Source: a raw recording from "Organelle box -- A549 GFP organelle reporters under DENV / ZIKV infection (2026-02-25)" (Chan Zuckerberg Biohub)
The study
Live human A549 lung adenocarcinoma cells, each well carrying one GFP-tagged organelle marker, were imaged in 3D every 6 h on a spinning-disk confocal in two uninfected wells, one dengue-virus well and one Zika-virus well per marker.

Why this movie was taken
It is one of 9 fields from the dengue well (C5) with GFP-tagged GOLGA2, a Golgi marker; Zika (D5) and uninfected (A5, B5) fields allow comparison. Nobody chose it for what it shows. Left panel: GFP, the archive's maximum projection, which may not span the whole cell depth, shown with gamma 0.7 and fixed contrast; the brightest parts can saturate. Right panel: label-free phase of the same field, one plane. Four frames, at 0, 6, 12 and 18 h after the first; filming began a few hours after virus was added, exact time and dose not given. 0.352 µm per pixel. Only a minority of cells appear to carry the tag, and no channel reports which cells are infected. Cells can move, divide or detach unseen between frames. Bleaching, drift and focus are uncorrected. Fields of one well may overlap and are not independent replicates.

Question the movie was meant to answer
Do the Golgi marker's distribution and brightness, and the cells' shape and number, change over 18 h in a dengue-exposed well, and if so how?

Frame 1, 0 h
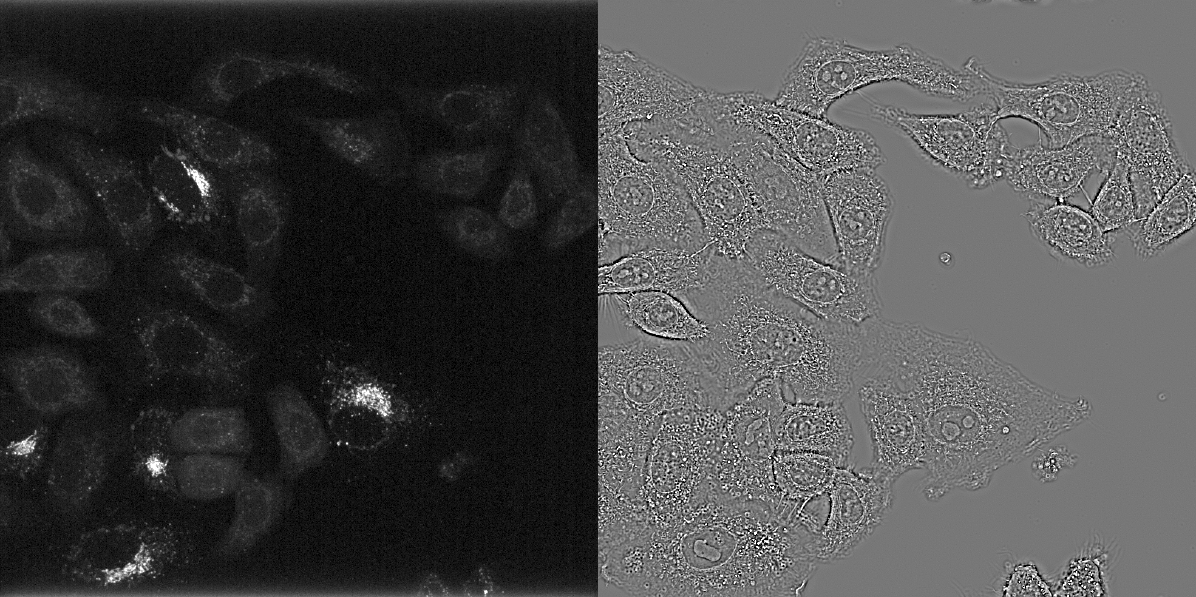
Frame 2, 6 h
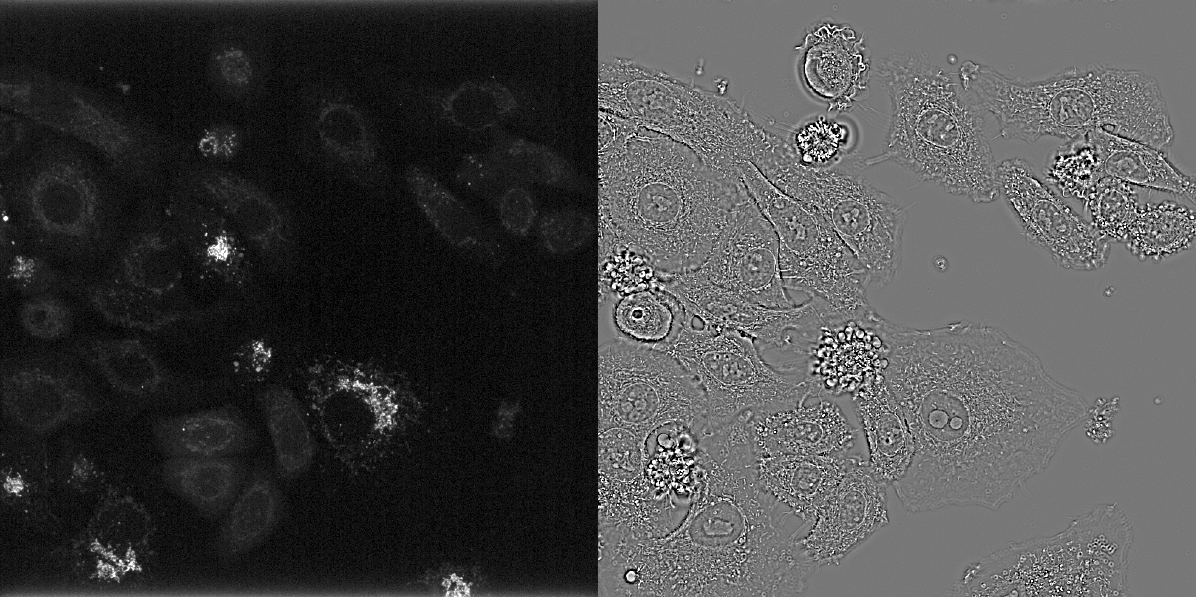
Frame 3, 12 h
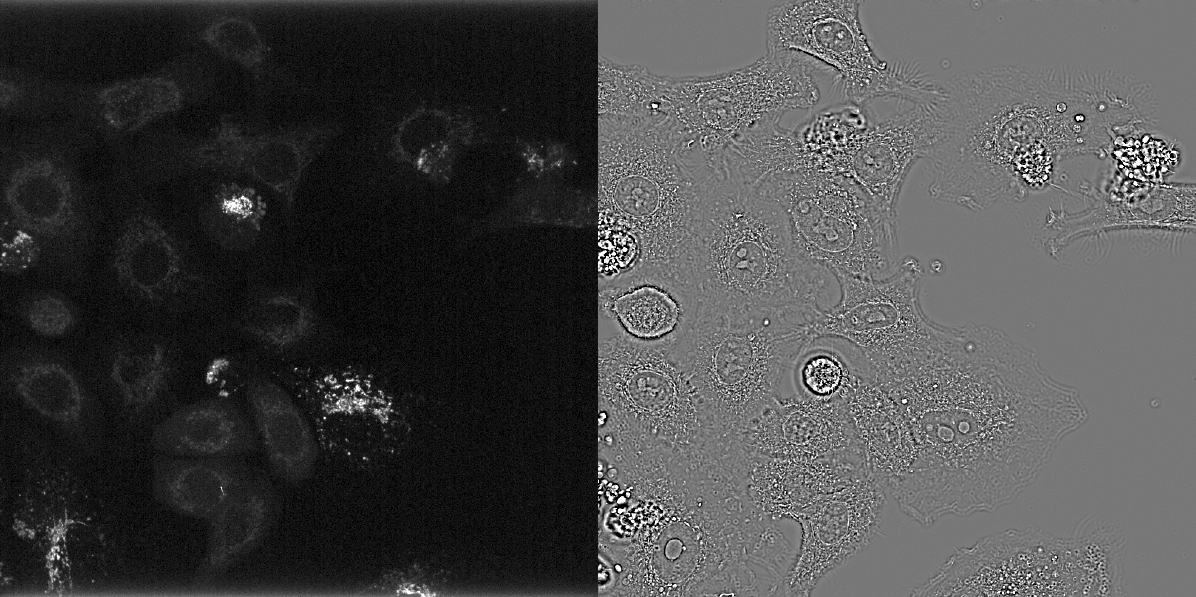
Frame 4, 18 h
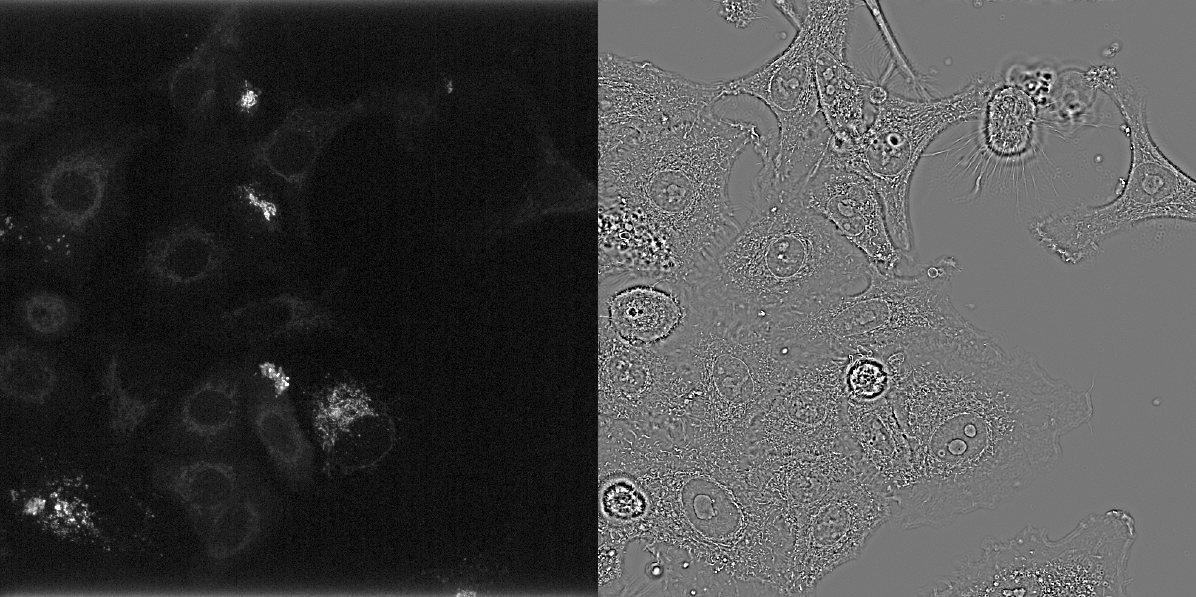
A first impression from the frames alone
Cell loss is front-loaded and then stalls. Seen: attached cells go from about 30 to 24, 20 and 20 (notes), and about five blebbed bodies already exist at 6 h. Inference: spreading infection might be expected to make death accelerate, whereas a fading burst suits a one-time stress (inoculum, handling, medium or light at the start), or a sensitive subpopulation dying first. Division and border crossing could hide continuing death.

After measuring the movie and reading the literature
Dengue-well cell deaths: early lean, not established
In this dengue-exposed field five of about eight visible deaths fell in the first six hours, but one of two other fields from the same well did not share that order and the numbers are too small to say that dying really slowed; the two uninfected fields showed no new dead cells.

Untested first: cause and mechanism. No infection marker, caspase signal, mock inoculum, inactivated virus or second dengue well exists here, and I opened three of nine dengue fields, all from one well.

The reader's counts hold. Attached cells go from about 30 to 24-25, 19-20 and 20, and five blebbed corpses are present at 6 h where none was at 0 h. New corpses by eye are 5, 1-3 and 0-1; a contrast detector gives 5, 1-3 and 0-2. Two cells blebbing at their edges at 6 h suggest that dying went on into the second interval, where about four or five more attached cells are lost. With about eight events, equal rates are not rejected (hand chi-square p about 0.2).

Other fields are split. DENV_8 is front-loaded (detector new 4-6, 1-3, 2-3). DENV_1 is not (by eye 3, 5, 2-3; detector 3-5, 4-5, 4-8). My two measures disagree about DENV_1's last interval, where the detector also marks granular live cells and edges. Pooled by eye, new corpses are about 13, 8-11 and 3-6, which favours slowing; pooled by detector they are 12-16, 7-11 and 6-13, which barely does. Pooled attached cells, about 97, 91, 79 and 76, lose most in the middle interval. So 'front-loaded' is not general, while slowing after 12 h is possible.

Controls narrow the cause. Two of two uninfected fields have no new corpse in six field-intervals, their cover grows and a cell divides. That makes a stress shared by all wells unlikely, though only two fields were seen. The one Zika field has few corpses, mostly late. Infection, inoculum toxicity and a well-specific event all remain open.

Could the data form have made it? The counts use one phase plane and four frames, not the GFP projection. Corpses that form and wash off within 6 h, or lie out of plane at 18 h, would be missed, and the latter would exaggerate a stall. Drift and focus changes are small.

The premise that death should accelerate is weak over 18 h: a dengue protease reporter in U2OS cells is half-maximal at about 14 h (PMC9640912).

No source paper was found. The nearest opened paper, PMC3817122, already reports death of dengue-infected A549 at 48 h. What is left is a coarse timing in three fields whose trend is not established. Corpse tracking in all nine fields and a UV-inactivated-virus well would decide it.

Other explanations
(a) A real wave in a sensitive or first-infected subpopulation that fades: about 25%. For: by-eye pooled decline and DENV_8. Against: DENV_1 order and chance level. No channel identifies infected cells, so untested. 
(b) Inoculum toxicity or an event confined to well C5: about 18%. For: absence in 2 of 2 uninfected fields, early onset. Against: new corpses still form at 6-12 and 12-18 h; first frame nearly corpse-free (1-2 bodies in each dengue field). Needs a mock or UV-inactivated well; not available. 
(c) Stress shared by all wells (imaging light, medium, plate handling): about 4%. The two uninfected fields show 0 new corpses in 6 field-intervals, rising cover (0.63 to 0.82; 0.50 to 0.73) and a dividing cell. Only two fields, so unlikely rather than excluded. 
(d) Pure counting artefact (border crossing, division, single plane): about 3% as sole cause; it cannot make five blebbed bodies at 6 h. 
The reader's premise that death should accelerate is weak over 18 h: in PMC9640912 the dengue protease reporter in U2OS cells first responds at about 8 h and is half-maximal at about 14 h after infection.

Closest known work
Nearest: PMC3817122 (opened at passages), dengue in A549 at MOI 0.5 and 5: sub-G1 death 4.1% and 16.2%, with 48 h infection per the figure legend. Same: death of dengue-infected A549. Differs: a single fixed endpoint in the passages read, no per-interval timing. 
PMC9640912 (opened at passages): live dengue-infected U2OS, reporter timing over about 20-24 h. Differs: other cell line, no death count in the passages read. 
PMC3360353 (opened): dengue/influenza co-infected A549 apoptosis, no time course in the abstract. 
PMC8024479 (opened at passages): review; lists Zika apoptosis in A549. 
PMC3847886, PMC7766445 (abstract openings only): dengue-induced cell death in HepG2 (first), autophagy delaying apoptosis (second). 
Left as new: only a 6 h count of new corpses in three fields of one well, whose trend is not established.

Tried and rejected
Texture thresholds of local s.d. above 40 or 50 marked live cells as well and were dropped. A wider kernel at 60-72 separated corpses better: at 72 every uninfected frame gives zero. At 66 it gives 1-2 false hits in uninfected first frames and hits in Zika frame 1 that include a rounded, probably mitotic, cell. Detector new counts in Zika (1-2, 0-1, 3-5) are higher than by eye (about 0, 0-1, 2) because of granular live cells. Linking radius 40-100 px does not change the order in main or in DENV_1's first two intervals by more than 1-2 events. My earlier statement that DENV_1 does not slow rested on the inflated detector count and is withdrawn: by eye it slows after 12 h. A search on single-cell death timing returned nothing relevant.

